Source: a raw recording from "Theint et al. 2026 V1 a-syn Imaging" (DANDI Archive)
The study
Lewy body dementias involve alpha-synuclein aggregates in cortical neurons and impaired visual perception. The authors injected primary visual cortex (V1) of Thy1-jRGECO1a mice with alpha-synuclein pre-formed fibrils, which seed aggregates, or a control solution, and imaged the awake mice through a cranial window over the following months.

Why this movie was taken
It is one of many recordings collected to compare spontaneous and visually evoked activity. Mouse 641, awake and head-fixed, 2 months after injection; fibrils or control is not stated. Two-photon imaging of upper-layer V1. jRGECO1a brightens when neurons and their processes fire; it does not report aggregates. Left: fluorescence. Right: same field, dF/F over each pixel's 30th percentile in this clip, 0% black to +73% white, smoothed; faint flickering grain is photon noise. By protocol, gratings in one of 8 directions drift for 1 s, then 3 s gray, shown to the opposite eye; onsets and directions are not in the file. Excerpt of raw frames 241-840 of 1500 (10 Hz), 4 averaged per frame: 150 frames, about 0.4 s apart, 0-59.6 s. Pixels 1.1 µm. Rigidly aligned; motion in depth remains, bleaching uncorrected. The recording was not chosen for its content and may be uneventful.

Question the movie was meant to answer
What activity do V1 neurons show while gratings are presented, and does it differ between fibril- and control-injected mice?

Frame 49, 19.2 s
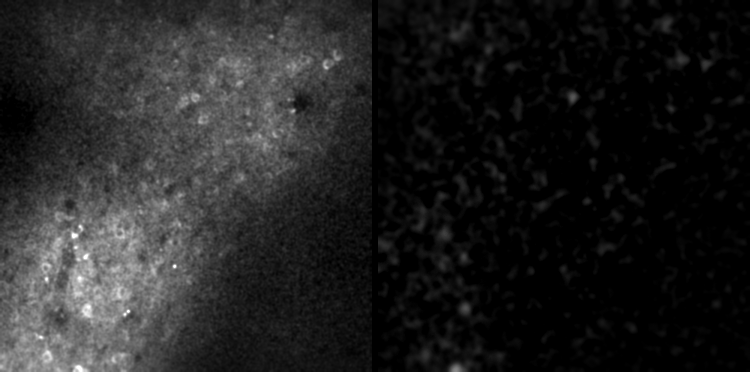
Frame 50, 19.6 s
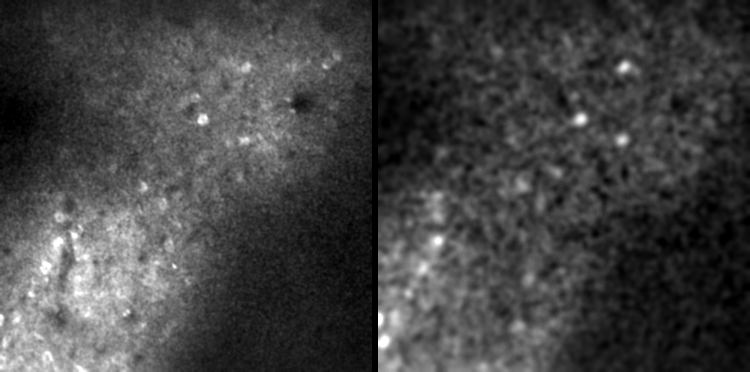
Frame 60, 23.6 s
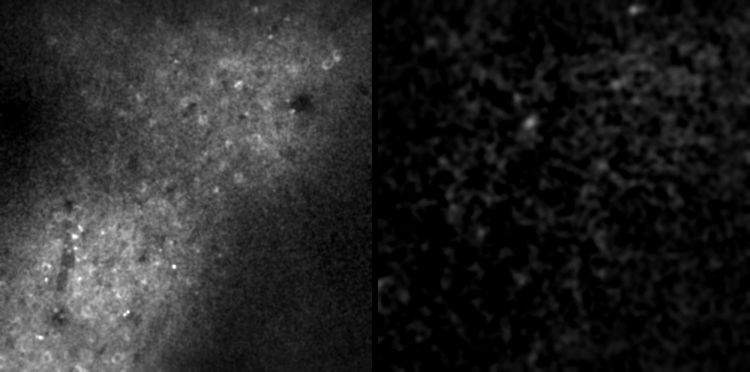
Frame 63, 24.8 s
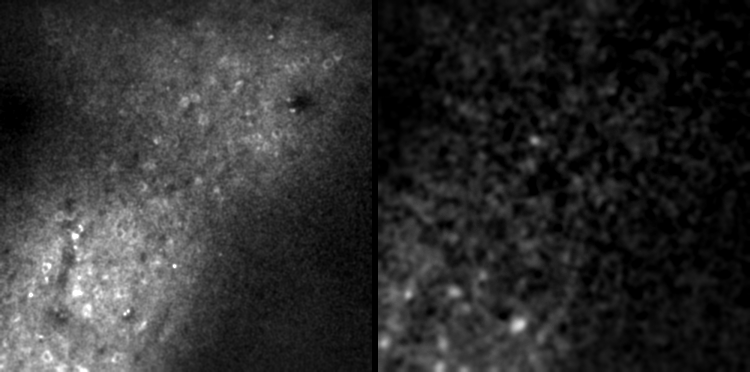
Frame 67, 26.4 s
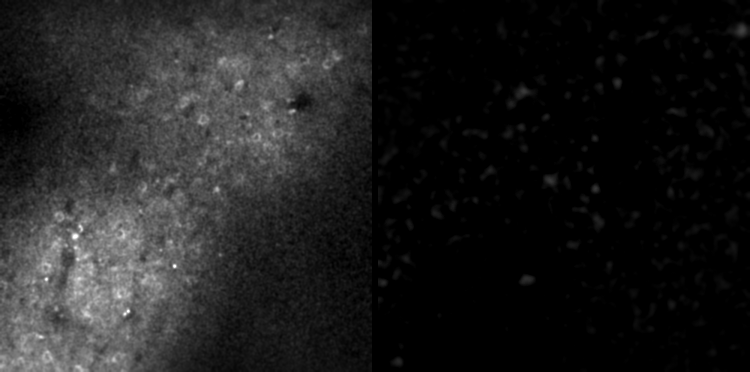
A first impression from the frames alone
The same three neurons fire together in two bouts eight cycles apart, and re-combine in other bouts. Seen: at 16.8 s and again at 49.2 s the same three sites stand out, by position in the close-ups, while the neuropil around them is already falling. At 28.8 s the pair is strong without the third cell. At 8.4 and 40.8 s, also eight cycles apart, the upper member of the pair appears again. The earlier notes gave the 32 s repeat as a population statistic; this names cells that carry it. Inference: direction-tuned cells replaying under a fixed order of eight gratings. The pair without the third member shows that the trio is not one optical unit such as a branching dendrite.

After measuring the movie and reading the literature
Three nearby neurons co-fire at eight-stimulus intervals
Three nearby spots in mouse visual cortex brighten together in four of fifteen response bouts at a lenient threshold (two at a strict one), at intervals of eight bouts, as expected if neurons with overlapping preferences were shown the same eight gratings in a repeating order, which could not be checked because the stimulus log is missing.

The decisive test, alignment to a stimulus log, could not be run: onsets and directions are not in the file. What follows on stimulus order is inference.

The cortex here is driven rhythmically, with a brightening every 4.0 s. Within that rhythm cells differ in which bouts they join. The three sites the first reader named are real. All three stand above neuropil in bouts 5 and 13, and stay bright while neuropil falls; in bout 8 the pair is strong and the third cell weak. At a lenient threshold the trio is co-active in 4 of 15 bouts (3, 5, 11, 13), giving two pairs eight bouts apart; at a strict one, in 2 of 15. The recurrence is unlikely by shuffling bouts (p=0.015 corrected for threshold), but the trio was chosen because it repeats.

Whether the three are special is unresolved. Counts show no excess over separate rates (4 against 2.4, P=0.13), whereas a threshold-free test does (p=0.020), and the pair is correlated across bouts (r=0.55). Shared tuning or a bout-wide gain would do this. They are not one obligate unit: the third cell drops out in bout 8, the upper cell in bout 4, and the lower member fires alone in bout 12. The lower member, 7.5 µm wide, may be a process. Of the three, only the upper cell shows a significant lag-eight repeat alone; so does a fourth neighbour not listed.

A repeating order of eight gratings is supported at population level. Over 204 sites lag eight is the top lag (p=0.007 corrected for phase), also far from the trio and without bout 11. Three of four grating clips show it and neither of two spontaneous clips does. Against it: the effect is small, rests on seven bout pairs, holds at 3 of 10 phases in this movie, fails in this same mouse a month earlier (p=0.24), and is absent at the field's own peak phase in mouse 627 (p=0.58). No common order could be aligned across sessions.

Could processing make it? Four-frame averaging, rigid alignment and a per-pixel baseline cannot create a 32 s repeat. Display clipping compresses peaks, and the 60 s excerpt limits the lag-eight pairs to seven. A depth shift may affect bout 11, not bouts 5 and 13.

The nearest paper opened, PMC5955581, already describes tuned and untuned V1 neighbours with variable single-trial responses to gratings. The source paper could not be opened. What remains is one ordinary example, with no bearing on fibrils because treatment is not stated.

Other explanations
1. Chance overlap of often-active cells, in a trio picked for repeating (about 15%). For: M and T are active in 10 and 11 of 15 bouts; counts do not exceed rates (P=0.13). Against: trio lag-8 p=0.012-0.023 and population lag-8 excess.
2. Extra coupling among the three beyond shared tuning, as a local assembly (about 5%). For: threshold-free joint firing p=0.020 and U-M r=0.55; U was never clearly active without M at 30-40% (5 of 5, P=0.084). Against: T drops out in bout 8, M+T without U in bout 4, M alone in bout 12. Shared tuning or bout-wide gain gives the same correlations.
3. One optical unit for all three (under 3%). Against: the same dissociations. U and M sharing some signal, or M being a process, is not excluded (M 7.5 µm).
4. Axial motion or neuropil residue (about 4%). Against: local, differing time courses; steady puncta in raw fluorescence. For: bout 11 contrast drop; T correlates with neuropil at 0.56.
5. Arousal or running with a 32 s rhythm (about 3%). Against: bout means were removed in the population test. No running data to check.

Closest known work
PMC5955581 (nearest; opened in passages): awake mouse V1 layer 2/3 with gratings in pseudo-random order; tuned and untuned neurons with highly variable single-trial responses, and functional triplet motifs. Same: neighbours with partly reliable joint responses. Differs: 72-347 neurons per field, known directions. Left as new here: only this one example.
PMC4040453 (opened in passages): 8 directions repeated 10 times, intermixed 'salt-and-pepper' preferences, variable reliability. Differs: light anaesthesia, OGB dye, known stimulus log.
PMC8376248 (opened in passages): ensembles in awake V1, evoked and spontaneous, recurring over weeks. Differs: one grating direction per mouse.
PMC4974656 (not opened, abstract opening only): weak spatial clustering of tuning in mouse V1.

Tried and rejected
- Common stimulus order across sessions by absolute trial number: max-over-shift p=0.18, 0.041, 0.38; the p=0.041 case peaks at shift 5 where about 0.65 was expected.
- Lag 4 as opposite direction: no excess (p=0.89).
- 'No excess joint firing', my first reading from counts: withdrawn, because a threshold-free test gives p=0.020.
- Lag-8 p values uncorrected for phase: replaced by corrected ones.
- First trace for U failed in a centre-refinement step on clipped pixels; repeated with fixed centres.

